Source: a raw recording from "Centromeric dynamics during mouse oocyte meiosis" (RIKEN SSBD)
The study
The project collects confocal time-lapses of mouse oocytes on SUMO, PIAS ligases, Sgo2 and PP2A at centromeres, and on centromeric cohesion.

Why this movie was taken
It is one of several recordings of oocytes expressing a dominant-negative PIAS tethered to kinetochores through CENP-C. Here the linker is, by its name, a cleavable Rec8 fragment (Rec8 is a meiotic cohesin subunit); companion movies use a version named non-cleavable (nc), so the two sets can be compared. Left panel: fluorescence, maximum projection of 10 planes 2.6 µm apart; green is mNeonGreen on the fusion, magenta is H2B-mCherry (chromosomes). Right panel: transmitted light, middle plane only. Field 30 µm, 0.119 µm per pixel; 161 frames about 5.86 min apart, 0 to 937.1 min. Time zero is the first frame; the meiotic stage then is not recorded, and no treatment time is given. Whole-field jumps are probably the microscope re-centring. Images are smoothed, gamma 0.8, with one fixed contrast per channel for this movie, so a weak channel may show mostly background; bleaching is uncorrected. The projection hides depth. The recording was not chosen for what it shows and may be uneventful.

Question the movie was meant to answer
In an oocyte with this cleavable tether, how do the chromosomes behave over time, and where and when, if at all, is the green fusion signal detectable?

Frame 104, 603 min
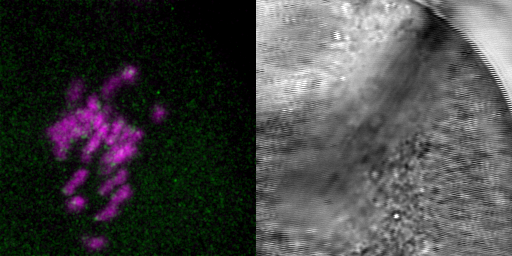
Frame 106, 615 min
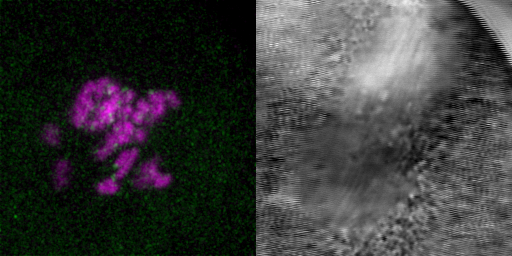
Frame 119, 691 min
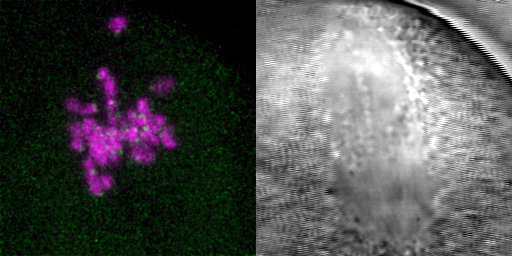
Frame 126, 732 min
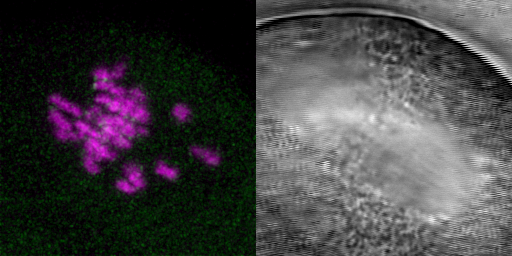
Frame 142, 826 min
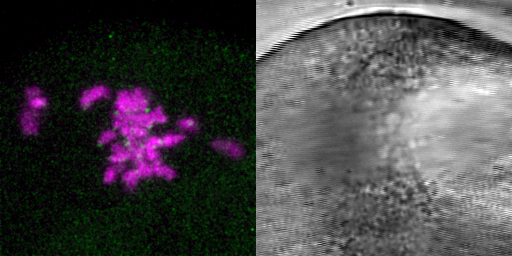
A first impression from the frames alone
Chromosomes stay scattered along a bipolar meiosis II spindle for more than five hours. Seen: from about 586 min short rods lie outside the central mass, and at 638, 668, 720, 750, 773, 826, 879, 908 and 937 min bodies still sit toward one or both poles, although the streaked spindle zone is long and bipolar. Meiosis I in the same oocyte gathered its bivalents into a plate. Established: mouse eggs normally hold dyads in a compact metaphase II plate. Inference: single chromatids after early loss of centromeric cohesion, or dyads with unstable attachments because kinetochore SUMO signalling is disturbed. One other oocyte with the same tether aligned well, so the effect is variable or unrelated to the tether.

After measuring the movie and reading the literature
Egg chromosomes stay scattered on second meiotic spindle
In this one mouse egg, several chromosomes or chromatids stayed away from the middle of the second meiotic spindle for nearly six hours; one of five companion eggs scattered in a similar way but mostly recovered, and the cause is not known.

What could not be tested comes first. These projections cannot tell single chromatids from dyads, there is no untethered control, and the source paper could not be read. The cause therefore stays open.

What is seen is firm for one oocyte. After anaphase I (474 min) the retained chromosomes packed, reopened at about frame 96 and never formed a clean metaphase II plate. In 64 of 64 frames from 90 to 463 min after anaphase I, at least one chromatin body lay more than 2 µm from the main mass. These bodies carried 11-16% of the signal and sat on both sides of the plate in 78% of frames. In late meiosis I the same oocyte had such bodies in 3 of 9 frames. Changing the threshold does not remove the effect. Projection can hide or merge bodies but is unlikely to produce this pattern. Normal alignment is complete about 150 min after anaphase I (PMC6680117).

It is not general. Of five companions, L50 (cleavable) scattered to about 370 min and then mostly aligned; L24 (cleavable) had a stray body at the end; L48 and both non-cleavable oocytes aligned. Two of four against none of two gives p=0.47, so no tether effect can be claimed.

Three causes were weighed. Single chromatids are slightly favoured (35%): early stray bodies are dim and often carry one green spot at one end, yet later ones are as bright as most others and their share of signal falls between chromatid and dyad. Extra chromosomes from unequal meiosis I (25%) fit a higher retained signal in telophase (0.68 against 0.43-0.52) and a cone pointing to the polar body. But in early anaphase L51 equals L48, which aligns, and at matched area in meiosis II three other oocytes read higher. Disturbed kinetochore SUMO acting on dyads (20%) is weakened because the non-cleavable 160701 oocyte keeps more green foci and aligns. Light damage or ordinary variation remains possible; same-day L48 and non-cleavable L12 aligned.

The nearest opened paper, PMC9858517, already shows single chromatids scattered on meiosis II spindles after Rec8 loss. What is left as new is one long recording of this appearance with this tether. From memory, the source paper concerns SUMO and cohesion across the meiosis I-II transition; searches 19-21, 29 and 38 did not find it. Chromosome spreads with centromere counts would decide between dyads and chromatids.

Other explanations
1. Extra chromosomes kept after unequal meiosis I, about 25%. For: retained/MI signal 15-85 min after anaphase I median 0.68 in L51 against 0.43-0.52 in five others; at matched area (58-80 µm²) 0.68 against 0.47-0.63; a cone pointing to the polar body at frames 85-88. Against: ranges overlap (0.56-0.81 against 0.38-0.64); in early anaphase L51 (0.60-0.62) equals L48 (0.59-0.60), which aligns; at matched MII area L51 (0.80) is below L50, nc-0628 and nc-0701 (0.90, 0.91, 0.89); projected signal is not additive and H2B signal rises; the polar-body set is cut by the field. My first reading that this was the probable background was too strong.
2. Dyads with unstable attachments from disturbed kinetochore SUMO, 20%. For: green foci persist in MII. Against: nc-0701 keeps more foci (32-38 against 21-27) and aligns; L24 keeps 16-22 and aligns; no SUMO or microtubule readout.
3. Light or culture damage, or oocyte-to-oocyte variation unrelated to the tether, 15%. For: 2 of 6 affected, no untethered control. Against: same-day L48 and nc-0628 align.
4. Slow prometaphase II only, <5% for L51 (no resolution by 463 min), reasonable for L50.
5. Projection of a tilted plate, <5%.

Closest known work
Nearest: PMC9858517 (passages opened): partial Rec8 loss scatters single chromatids on the MII spindle, persistently after F-actin loss; same appearance, but induced at MII and with chromatid identity shown. 
PMC6680117 (passages opened): normal mouse MII in 3D; about 40 min to interkinesis, 40 min interkinesis, 70±20 min congression; excursions up to 15 µm in prometaphase II, then about 2 µm from the equator. Differs: L51 has not settled by 463 min. 
PMC12618256 (passages opened): Rec8 degradation, also during MI, gives single chromatids and scatter in MII. 
PMC8629431 (passages opened): Rec8 cleavage and sister kinetochores; no scatter result in the passages read. 
PMC10172491 (passages opened): SUMO at centromeres, review; nothing on this. 
Abstracts only: PMC11442388 (Aurora B/C and MII alignment), PMC11496499 and PMC5222697 (SUMO and alignment in mouse and worm oocytes). 
Left as new: only one long recording of this appearance in an oocyte with this tether; no new mechanism.

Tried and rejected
Excess retained chromatin as the main explanation: weakened by early-anaphase and area-matched MII values. Exact chromosome counts: scale-dependent. Sorting chromatids from dyads by single-body intensity: ambiguous and changes with time window. Sorting by green spot number: near noise and unresolved. Green cleavage readout: focus counts do not separate the two tethers. Polar-body chromatin total: cut by the field edge. Also against a specific MII effect: the L50 oocyte had far bodies in 8 of 8 late-MI frames and L24 in 8 of 9, so this metric also picks up looser or en-face MI plates.

